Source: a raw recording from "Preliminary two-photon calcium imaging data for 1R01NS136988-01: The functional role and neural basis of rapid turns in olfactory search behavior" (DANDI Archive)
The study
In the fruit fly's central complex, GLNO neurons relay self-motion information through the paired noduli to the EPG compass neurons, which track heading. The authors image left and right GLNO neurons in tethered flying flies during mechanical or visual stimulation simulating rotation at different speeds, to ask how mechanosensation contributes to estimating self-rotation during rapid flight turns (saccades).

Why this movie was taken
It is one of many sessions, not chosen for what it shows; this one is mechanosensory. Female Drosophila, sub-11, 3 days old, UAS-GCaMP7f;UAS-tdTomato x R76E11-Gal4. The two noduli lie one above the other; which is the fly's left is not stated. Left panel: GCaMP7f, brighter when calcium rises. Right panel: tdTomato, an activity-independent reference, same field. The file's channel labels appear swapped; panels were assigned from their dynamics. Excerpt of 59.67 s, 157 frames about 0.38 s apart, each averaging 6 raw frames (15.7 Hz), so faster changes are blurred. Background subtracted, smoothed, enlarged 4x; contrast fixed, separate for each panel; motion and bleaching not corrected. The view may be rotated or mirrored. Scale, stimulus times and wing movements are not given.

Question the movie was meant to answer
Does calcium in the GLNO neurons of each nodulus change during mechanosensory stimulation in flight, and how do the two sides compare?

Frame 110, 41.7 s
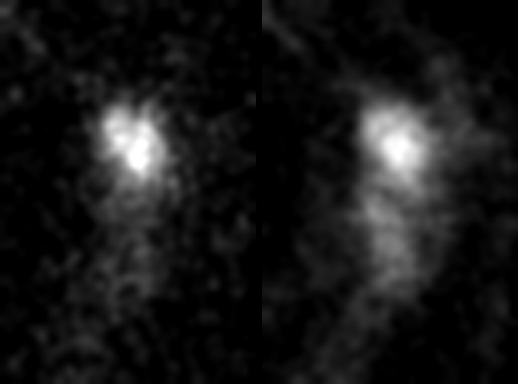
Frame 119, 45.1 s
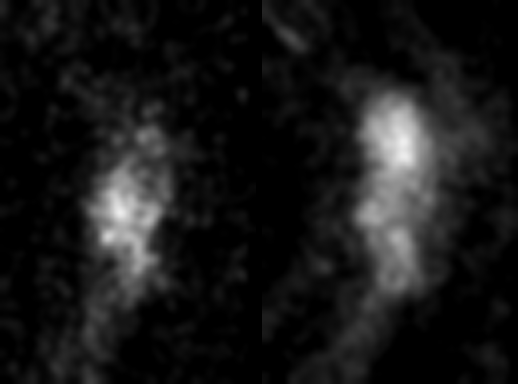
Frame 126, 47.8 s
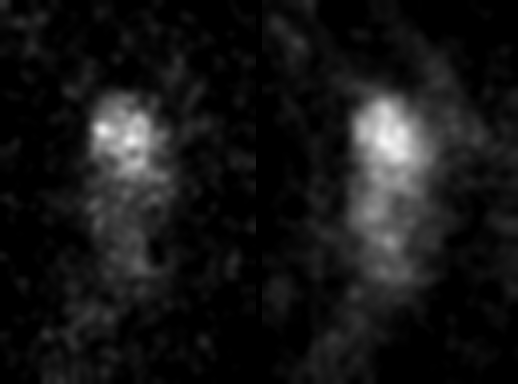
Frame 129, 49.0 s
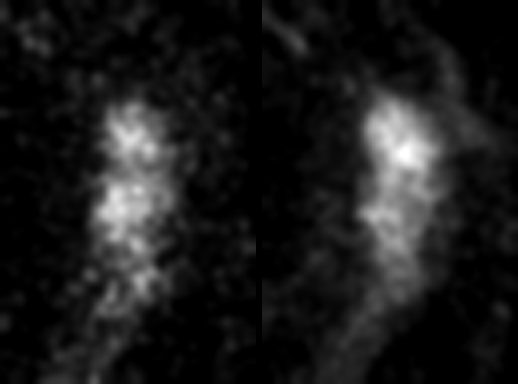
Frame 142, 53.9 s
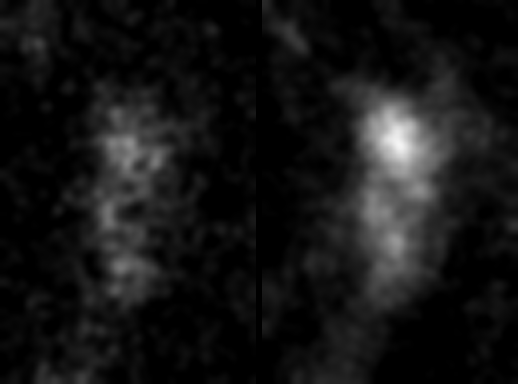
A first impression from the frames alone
Both noduli are strongly active together, as if a shared drive were added to the opposing turn signal. Seen: GCaMP7f is high in both noduli at about 9.9-10.3 s and, on and off, from 48.6 to 51.6 s. In the second episode the upper side dips and recovers while the lower stays high. tdTomato keeps its upper-dominated pattern and rises only slightly. Established: in the usual model the left-right difference of GLNO activity moves the heading signal, so a common rise should move it little. Inference: a common signal (flight effort, arousal, airflow, vibration) may ride on the rotation signal, and could set the gain of the PEN cells if GLNO output is inhibitory, as has been proposed. Two opposite turns blurred together by frame averaging and slow indicator decay are the main alternative for the short episode, but explain roughly three seconds of overlap less easily.

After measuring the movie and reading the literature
Left and right turn-signal neurons sometimes bright together
In four of four recordings of flying flies given mechanical stimulation (three flies), the left and right nerve endings that feed turning information to the brain's compass were sometimes bright together, but they switched on at different moments, and rapid alternation blurred by slow imaging has not been ruled out.

First, what could not be tested: the files hold no raw 15.7 Hz frames, stimulus times or wingbeats. So whether both sides are truly active at the same instant, and why, stays open.

GLNO neurons provide input in the noduli to PEN neurons, which move the heading signal (PMC9477501). In walking flies the difference between left and right PEN noduli follows angular velocity (PMC5440168). A time when both sides are high is therefore worth checking.

It is there. Both noduli reach their usual peaks at frames 27-28 (1.08/1.03, 1.02/1.07) and overlap again at 128-130 and 134-136, separated by an upper-side dip. The images match the sum of lone-upper and lone-lower patterns (R2 0.97), the lower neurite brightens with the lower side, and tdTomato rises no more than when one side acts alone. In one other movie tdTomato rises slightly more, so a small optical part is possible there.

It repeats in four of four mechanosensory movies from three flies, at 11-13% of frames, and in none of two visual-yaw movies from two flies. Normalising to the maximum lowers this to 6-9%, still against zero. Fly, frame rate and stimulus timing differ too, so modality as the cause is untested.

The proposed shared drive fares badly. Starts are staggered in both main episodes. Large joint rises show no clear excess over time-shifted traces in any of the four movies (1 versus 2.4 in the main one; one movie is marginally above, 3 versus 2.5). Overlap is no greater than for independent sides, and the sides are anticorrelated (r -0.14 to -0.57). The data show weakened mutual exclusion, not a common push.

Blur is almost as likely as true overlap. Each frame averages 0.38 s, the indicator decays slowly, and mechanosensory movies switch sides more often. Simulated strictly exclusive turns with mild indicator saturation reproduce the amount of overlap (5-12%), and visual movies sped up threefold reach up to 9%. Against blur, exclusive turns without saturation give at most 2.5% median, visual movies sped up twofold give 0-3%, and peak summed activity is above the simulated range for mild saturation in four of four movies; the three-frame joint level is clearly above it only in the main movie. Strong saturation raises the peaks but predicts far too much overlap.

The record reports no such result and names no paper. No searched paper described GLNO activity in flight, though the search covered only part of the literature. Raw-rate traces within single-direction stimulus epochs would decide.

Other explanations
1. Fast opposite turns merged by 6-frame averaging, indicator decay and saturation (about 40%).
For: with mild saturation, simulated exclusive turns give 5-12% median overlap, matching the observed 11-13%. Overlap sits near dominance switches, and mechanosensory movies switch more often (0.32-0.57/s vs 0.17-0.25/s). Visual movies artificially sped up 3x with indicator decay restored reach 0-9% overlap. The source concerns rapid turns and several speeds.
Against: without saturation the simulation gives 0-2.5% median; peak sums are too high in 4 of 4 movies; visual movies sped up 2x give only 0-3%. Very strong saturation lifts peaks (sum 95th percentile 1.90-1.97) but then predicts 24-45% median overlap, far above that seen. Unequal bursts could still narrow these gaps.

2. A common drive (flight effort, arousal, airflow, vibration) added to both sides (about 10%).
For: summed activity is high in episodes. Against: no excess of joint onsets, staggered starts, anticorrelation. A slow common gain change is untested.

3. Leakage, focus or motion (about 3%). Against: tdTomato, neurite and core ROIs in main. For: slightly raised tdTomato in other5.

The modality contrast has its own rivals: different flies (3 vs 2), imaging plane, frame rate and stimulus timing, none separable here.

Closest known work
Nearest: PMC5440168 (opened in part; Turner-Evans 2017). Same: left and right noduli imaged; their difference tracks angular velocity (R 0.65, 10 flies), largely indifferent to forward speed. Differs: PEN not GLNO, walking in darkness not flight, no bilateral episodes noted in the passages read. Left as new: simultaneous bright GLNO noduli in tethered flight, if raw-rate data confirm it.
- PMC9477501 (opened in part; Hulse 2021). GLNO provide input to PEN neurons; LNO-class neurons likely inhibitory. Anatomy only.
- PMC7793622 (opened in part; Currier 2020). LNa input neurons, directional airflow tuning. Different LNO type; non-flying flies, one hemisphere's neurite.
- PMC10354172 (opened in part). Bee noduli input neurons: four cells tuned to translation direction, so joint left-right activity is conceivable. Different species and cell type.
- PMC10175609 (opened in part). Locust columnar neurons tuned to yaw; not GLNO.

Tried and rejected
Leakage, bleed-through, defocus, motion, saturation and duplicated frames were tested and found unlikely in main.

My first alternation model suggested a ceiling of 1 for summed activity, but that ceiling is not calibrated: visual movies without overlap reach 1.53 and 1.39. I replaced it by a simulation passed through the same normalisation, which weakens the case against blur.

Deconvolution with tau 0.4 or 0.8 s leaves drive overlap in 7-10% of main frames, below the independent expectation, and 0-0.8% in visual movies. Block-bootstrap intervals for overlap exclude zero in the mechanosensory movies (main 3.5-20.8%), but a count that cannot go negative makes this a weak test. The upper neurite in main is dim and may not be the GLNO tract. The template fit failed for visual movies, which have no both-high frames.

